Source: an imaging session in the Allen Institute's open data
# In a moving mouse, a still picture passes from cells that fade to deeper cells that build

A picture that stops changing is supposed to fade from the visual system. In this mouse's primary visual cortex it never disappeared. Motionless stripes stayed on the screen for up to a minute, and the cortex went on reporting them for as long as they were there. What changed was which cells did the reporting. One set, commoner near the surface, answered within a fraction of a second and then subsided. Another, commoner below about 240 µm, started weakly and kept growing for ten seconds or more. The average of all cells hid this exchange, showing only a brief bump followed by a nearly flat line. The animal was rarely still, and the growth was much weaker when it moved little.

The mouse, a beginner at its task, made little use of any of it. Its cortex registered 98% of the changes on the screen, while its licking overall was not reliably better than chance.

## The circuit and the experiment

Primary visual cortex receives signals from the eye by way of the thalamus. They arrive mainly in layer 4 and pass up to layers 2 and 3, where excitatory cells are interwoven with several kinds of inhibitory cell. Above these lies layer 1, whose few neurons are inhibitory. Many cortical cells prefer edges of one orientation. "Simple" cells also care where the light and dark parts fall, whereas "complex" cells do not.

The animal was a 103-day-old male whose neurons, excitatory and inhibitory alike, made a calcium indicator (jGCaMP8s) concentrated in the cell body. Two-photon imaging followed 1,632 neurons for an hour, about 9.5 times a second, at eight depths from 45 to 317 µm under one patch 400 µm wide. That spans layer 1, layers 2 and 3, and perhaps the top of layer 4. Activity is given as the percentage rise in fluorescence over a cell's baseline, an indirect measure of firing.

The mouse was head-fixed on a running disc, at the first stage of training in which water must be earned. A stationary black-and-white grating filled the screen and now and then turned by 90°, with no blank in between (Groblewski et al., 2020). A lick within a second of the turn earned water, and a premature lick postponed the turn. There were 271 changes, and each grating stayed for 7 to 61 s, typically 10. Cells began to respond 40 to 60 ms after the screen changed.

There were four gratings, two vertical and two horizontal (taking 0° as vertical). The members of each pair, called twins here, differed by a half turn, which in this protocol should swap the black and white bars. All measurements below come from this one session.

## Four gratings hold four different sets of cells

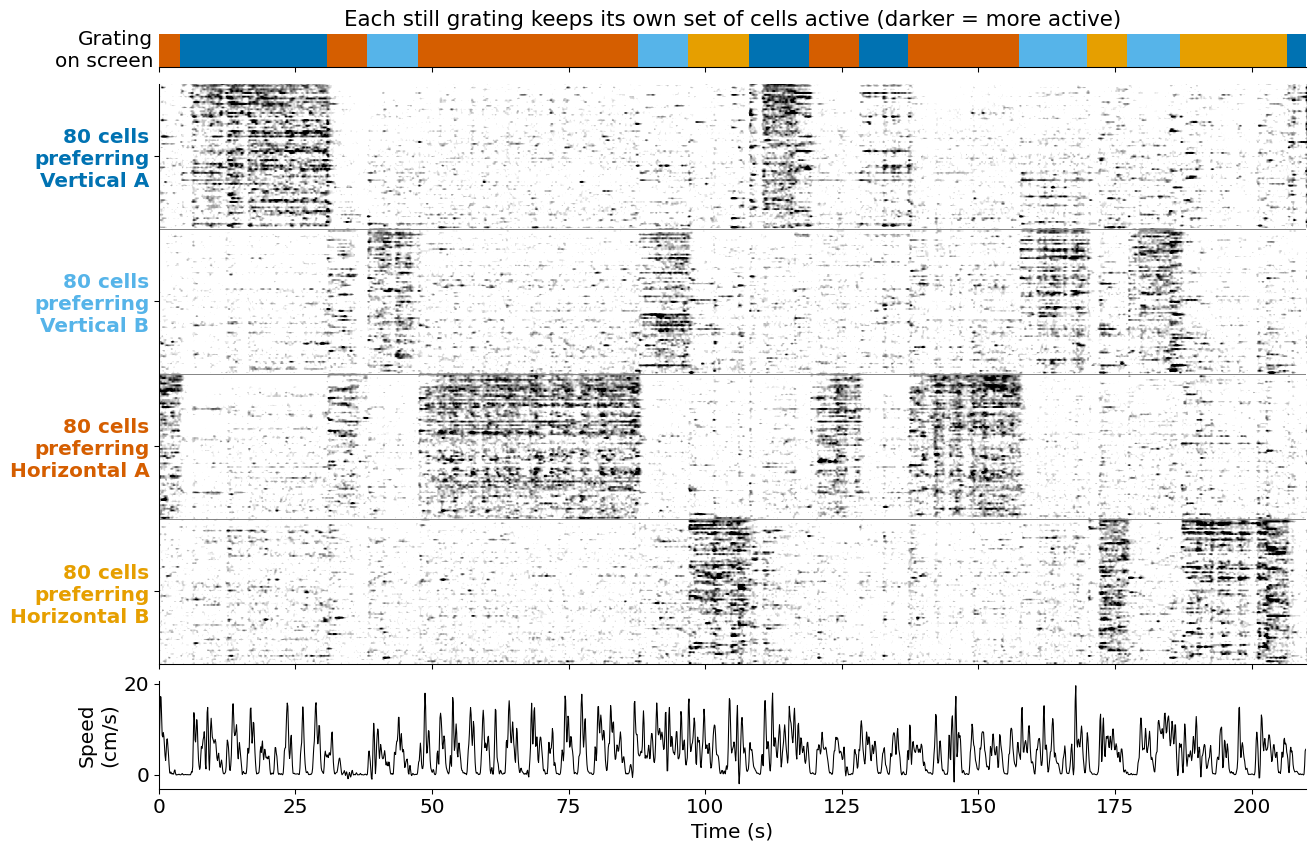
The figure shows three and a half minutes in the life of 320 strongly selective cells, picked for their behaviour in the rest of the hour. Each group usually switches on with its own grating and stays on until that grating leaves.

Such lasting selectivity was widespread. From three seconds after a change onward, 91% of cells distinguished the gratings better than chance. In 34% the effect was strong, meaning that grating identity explained over a quarter of the variation between presentations. Once the first second had passed, a single tenth-of-a-second snapshot of the population identified the grating 97% of the time in withheld parts of the session. Beyond 20 s the figure was 99.5%.

The task concerns only orientation, yet the cells did not group the gratings that way. Measured against the two perpendicular gratings, the typical strongly selective cell gave its favourite's twin just 2% of the response it gave the favourite. Only 11% of these cells gave the twin more than half. Across the population, orientation accounted for 36% of the reliable differences between gratings. Four unrelated pictures would give 33%, and ideal complex cells 100%. To this patch of cortex, the two vertical gratings were about as different from each other as either was from a horizontal one.

The four sets were almost completely intermingled. Neighbours within 30 µm shared a favourite 27% of the time, against 24% for cells more than 250 µm apart. Preference for one twin over the other did shift gradually across the patch, but position explained only 1 to 3% of its variation among cells.

The likely explanation is that lasting activity comes mostly from cells that behave like simple cells, each reporting the arrangement of light and dark in its own small piece of the scene. With only four gratings, true orientation tuning cannot be separated from a preference for local brightness.

## Some cells fade while others build

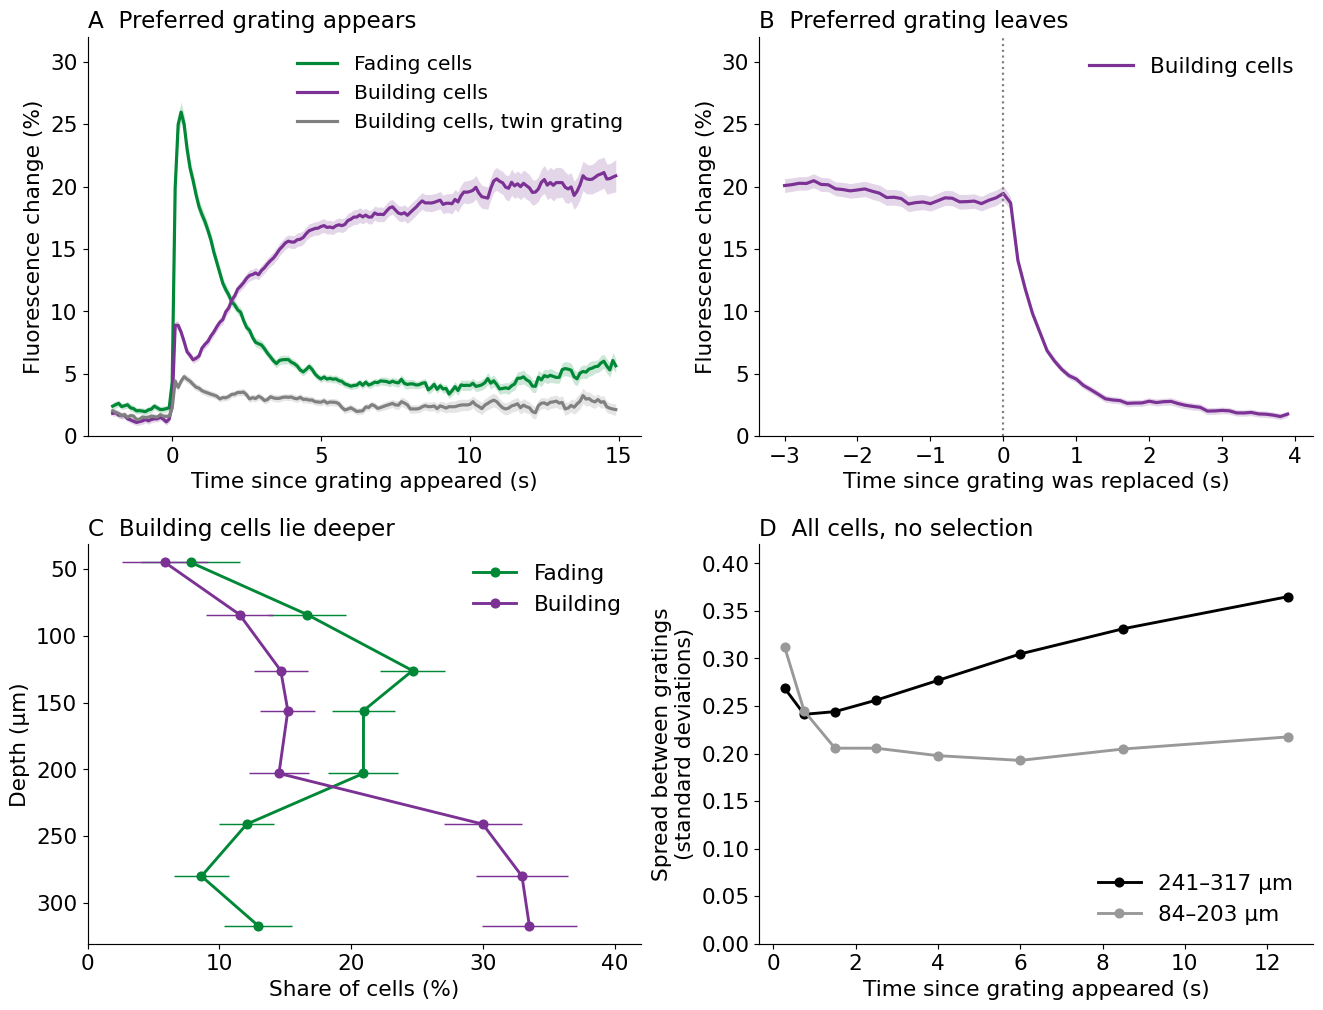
Between the first 1.5 s of their preferred grating and about six seconds in, 282 cells (17%) reliably lost activity and 334 (20%) reliably gained it, in both cases by more than they did for other gratings. These fading and building cells are the two ends of a continuum. Panel A shows each kind on presentations that played no part in choosing the cells. Shading and error bars in the figures are standard errors.

Fading cells peaked at 26% about 0.3 s after their grating appeared, then decayed with a time constant of 1.3 s to about 4%. Building cells gave a small blip of 9%, dipped to 6%, and then climbed to 17% at six seconds and 20% at 10 to 15 s. Their time constant was 4 s (95% interval, 3 to 6 s), and the two curves crossed at two seconds. The climb appeared in 69 of the 74 presentations that lasted over 15 s. In the 13 that lasted over 30 s, it levelled off and held.

The pattern across cells therefore changed while the picture did not. The pattern that told twins apart in the first 0.4 s correlated at only 0.34 with the one doing so at 10 to 15 s, although each repeated itself at about 0.85. Meanwhile mean activity stood at 3.9% at one to two seconds and 3.8% at 10 to 15 s.

Building cells climbed for all four gratings, in every quarter of the hour, and after changes that brought no reward. The surrounding tissue carried only about 6% as much selective signal as the cell bodies. Nor was the indicator merely sluggish, because the same cells lost half their signal within 0.4 s when the grating left (panel B).

The effect is smaller in firing events estimated from the fluorescence. From one to two seconds until 10 to 15 s, the building cells' advantage for their favourite over its twin grew 3.2-fold in fluorescence but only 1.8-fold in events. Across all cells, the late differences between gratings were as large as those of the first half second in fluorescence, but only 37% as large in events. Accumulating calcium may exaggerate the climb, or the estimate may miss steady firing.

Opposite forms of adaptation are known in this tissue. During ten-second drifting gratings, about as many layer 2/3 pyramidal cells gain sensitivity as lose it. The direction depends on the balance of input from two inhibitory classes, with parvalbumin cells driving the loss and some somatostatin cells driving the gain (Heintz et al., 2022). This session shows a similar division for a picture that does not move. The blip, dip and climb would fit a steady visual drive that is first checked by inhibition and then slowly released. That is a guess, since cell types could not be told apart here.

## The balance tips with depth

Between 84 and 203 µm, fading cells outnumbered building cells, 21% to 14%. Between 241 and 317 µm the order reversed, with 11% fading and 32% building (panel C). The shift was abrupt: building cells made up 15% of the population at 203 µm and 30% at 241 µm. Judged by estimated firing, building cells were still twice as common at depth, but only about equalled fading cells there.

The difference does not depend on sorting cells into kinds (panel D). Taking every cell, the spread between responses to the four gratings grew by 50% (standard error 6) in the deep group from one to two seconds until 10 to 15 s. In the upper group it grew by 6% (standard error 5), after first falling by a third. Deep images are hazier, but removing all of the surrounding glow left the growth at 52% and 7%. Estimated firing events kept the order while narrowing the gap, with a 10% gain at depth and an 8% loss above.

The 51 cells at 45 µm, presumably layer 1 inhibitory neurons, behaved differently again. Only 22% gave a fast response to changes in general, compared with 67% of the upper group and 48% of the deep group. Their average was a slow swell that peaked about two seconds after a change, at under 1% when the mouse earned nothing and 2.5% when it earned water and ran faster.

One reading is that cells nearer the thalamic input keep a running description of the scene, while those above them give more weight to what is new. Each depth was sampled by only one plane, so the position of the step should not be taken for a layer boundary.

## A departing grating leaves its negative

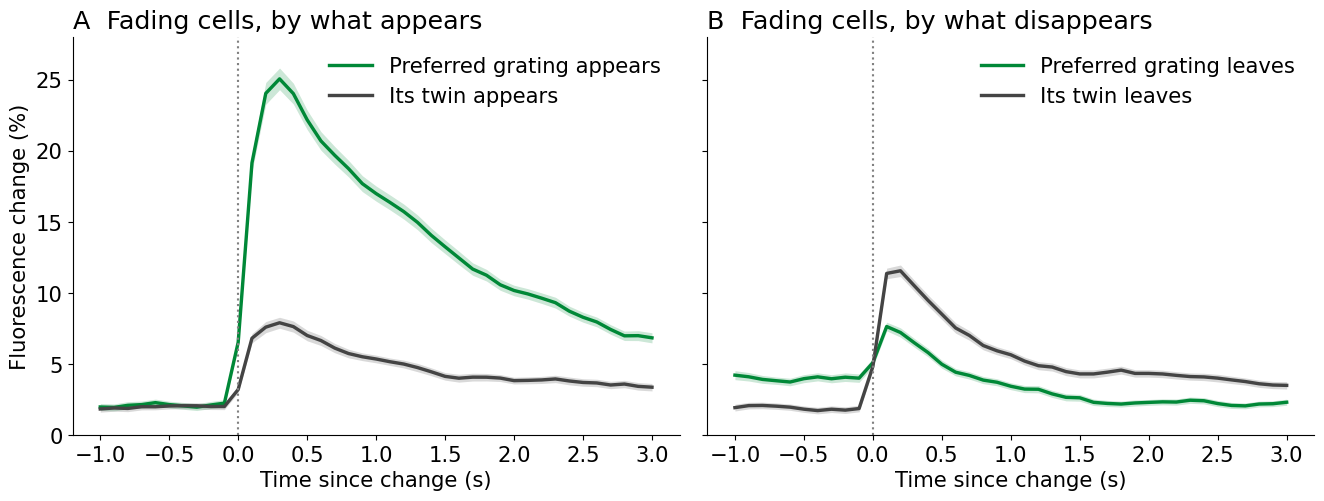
Fading cells responded to what had vanished as well as to what had arrived. In the first 0.3 s they reached 23% when their preferred grating appeared and 7% when its twin appeared (panel A). On departure the preference reversed, though the gap was about a quarter as large (panel B). They reached 11% when the twin was taken away and 7% when the favourite was, although in both cases a perpendicular grating took its place.

The reversal appeared at 83% of changes and lost half its size in about a second. Leftover calcium cannot explain it, because that would favour the grating that had just been driving the cell. Across all cells, the pattern left by a departing grating was negatively correlated with the pattern evoked by its arrival, at −0.39 for the vertical pair and −0.46 for the horizontal pair. Building cells showed no such reversal in fluorescence, though their decaying signal could have hidden one.

This is how cells should behave if they partly subtract the old picture from the new. Removing a dark bar brightens that spot, much as adding a light bar does. The result resembles a negative afterimage and could be inherited from adaptation in the retina or thalamus. It was about as large after short presentations as after long ones, so whatever adapts had largely finished within seven seconds.

Departures also explain most of what looked like suppression. One to two seconds after a missed change, 22% of all cells, and about a third of the deep ones, were below their earlier level. These cells dropped by 13 percentage points when their favourite had just left, but by only 2 when the change did not involve it, though they then had little activity to lose. Lost drive could account for most of the drop, without ruling out added inhibition.

## Each burst of running turns the picture back up

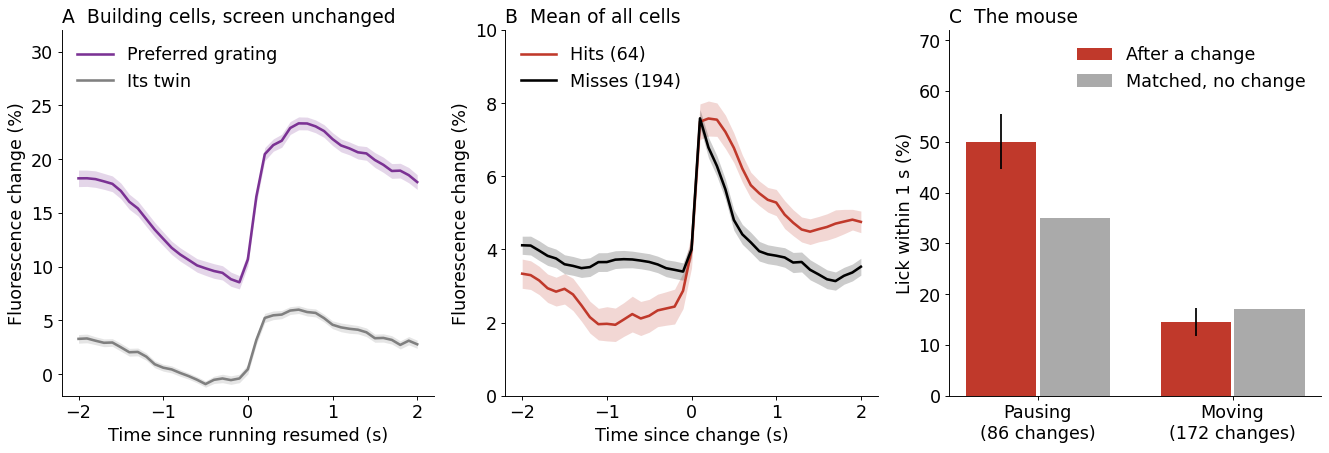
This mouse moved in fits and starts. It paused 641 times, typically for 0.8 s and about every four seconds, and it often licked half a second after setting off again. The lasting activity rose and fell with this rhythm, which produces the fine vertical striping in the first figure.

With their preferred grating on the screen, building cells sank to about 9% by the end of a pause and regained 20% within roughly 0.2 s of the mouse moving off (panel A). The surge also occurred when no lick followed. Over the whole session they averaged 22% during running and 11% during pauses. With the twin on the screen, the values were 4% and about zero. Running thus enlarged the selective part of the signal 1.7-fold. Within single presentations the enlargement averaged 1.4-fold, appearing in 203 of the 218 that allowed a comparison. A general glow would not be expected to depend on which grating was showing.

The slow climb also went with movement. In the 27 presentations that began with little running (averaging under 2.5 cm/s), the building cells' advantage over the twin rose only from 4 to 7 percentage points by six seconds, against 6 to 17 in the others. Most came early in the session, but the nine later ones agreed.

Almost no cells preferred rest. Activity rose with running in 97% of cells and fell in under 1%. Part of that unanimity is shared background, since the strictest correction gave 77% and 5%. Pauses weakened the picture without erasing it, and the population still identified the grating in 94% of paused moments. No pause exceeded eight seconds, however, so the picture might yet fade in a mouse that truly rested.

Running is known to amplify visual responses, and excitatory cells that respond to it during visual stimulation largely fail to do so in darkness (Pakan et al., 2016). Amplification of a standing visual input is therefore one likely mechanism. There is also a plainer possibility: each stride may jiggle the eye and refresh the image on the retina. No pupil or eye measurements were available to separate arousal from eye movement.

## Sometimes the cells switch when the screen does not

Occasionally one group of active cells gave way abruptly to another in the middle of an unchanged grating. The 31 minutes lying well clear of any change held 18 large switches, a count that depends on where the line is drawn. In a typical one, about 100 cells rose and 90 fell by more than their usual range of fluctuation (one standard deviation). At ordinary moments about 30 did each. Running speed was similar before and after, and the cells involved disproportionately preferred the grating on the screen, which argues against a slip of focus.

A shift of gaze is the natural guess, because it would move the bars across cells that care exactly where the bars fall. Head-fixed mice make rapid eye movements of about 7°, almost all horizontal (King et al., 2023), and these should disturb vertical stripes most. The evidence is mixed. The population sometimes signalled one vertical twin for seconds while the other was showing, and such confusions made up 79% of its errors. But about three quarters of them came from six presentations in the first eight minutes. The switches themselves showed no clear bias, with about half of the 50 largest falling during horizontal gratings.

## The cortex registers changes that the mouse lets pass

Apart from 13 changes that came with free water, the mouse earned its reward on 64 of 258 changes (25%). It also licked on 5 of 31 sham changes (16%) and cut short 59% of all trials by licking early. A lick followed within a second of 26% of changes. At unchanged moments matched for running and for time since the last lick, the expected rate was 23%, which is not reliably different.

The cortex was not the weak link. Within 0.3 s, the pattern across cells marked 98% of the changes that the mouse caught and 98% of those it missed, with one false alarm in 271 unchanged moments. The initial peak was almost the same on hits and misses, 7.5% and 7.2% (panel B).

The cortex was quieter in the second before hits, at 2.3% against 3.6%, which might suggest that a quiet cortex detects better. But hits tended to follow pauses, and the difference vanished once running was taken into account. The later excess on hits coincided with running, licking and drinking, and cannot be assigned to reward.

There was one hint of real detection (panel C). When a change found the mouse pausing or nearly so, it licked 50% of the time against an expected 35% (p about 0.01). When it was moving, it licked 15% of the time against an expected 17%. This division was chosen after seeing the data, and the excess was not reliable under every definition of a pause. If real, it suggests that a change could prompt a lick only when the mouse was already poised for its next burst.

At this stage, then, the signal the task requires is already present in visual cortex, and what the animal seems to lack is a dependable link from that signal to licking. Whether the slow build-up survives training, and whether it would survive holding the image perfectly still on the retina, are questions this session leaves open.

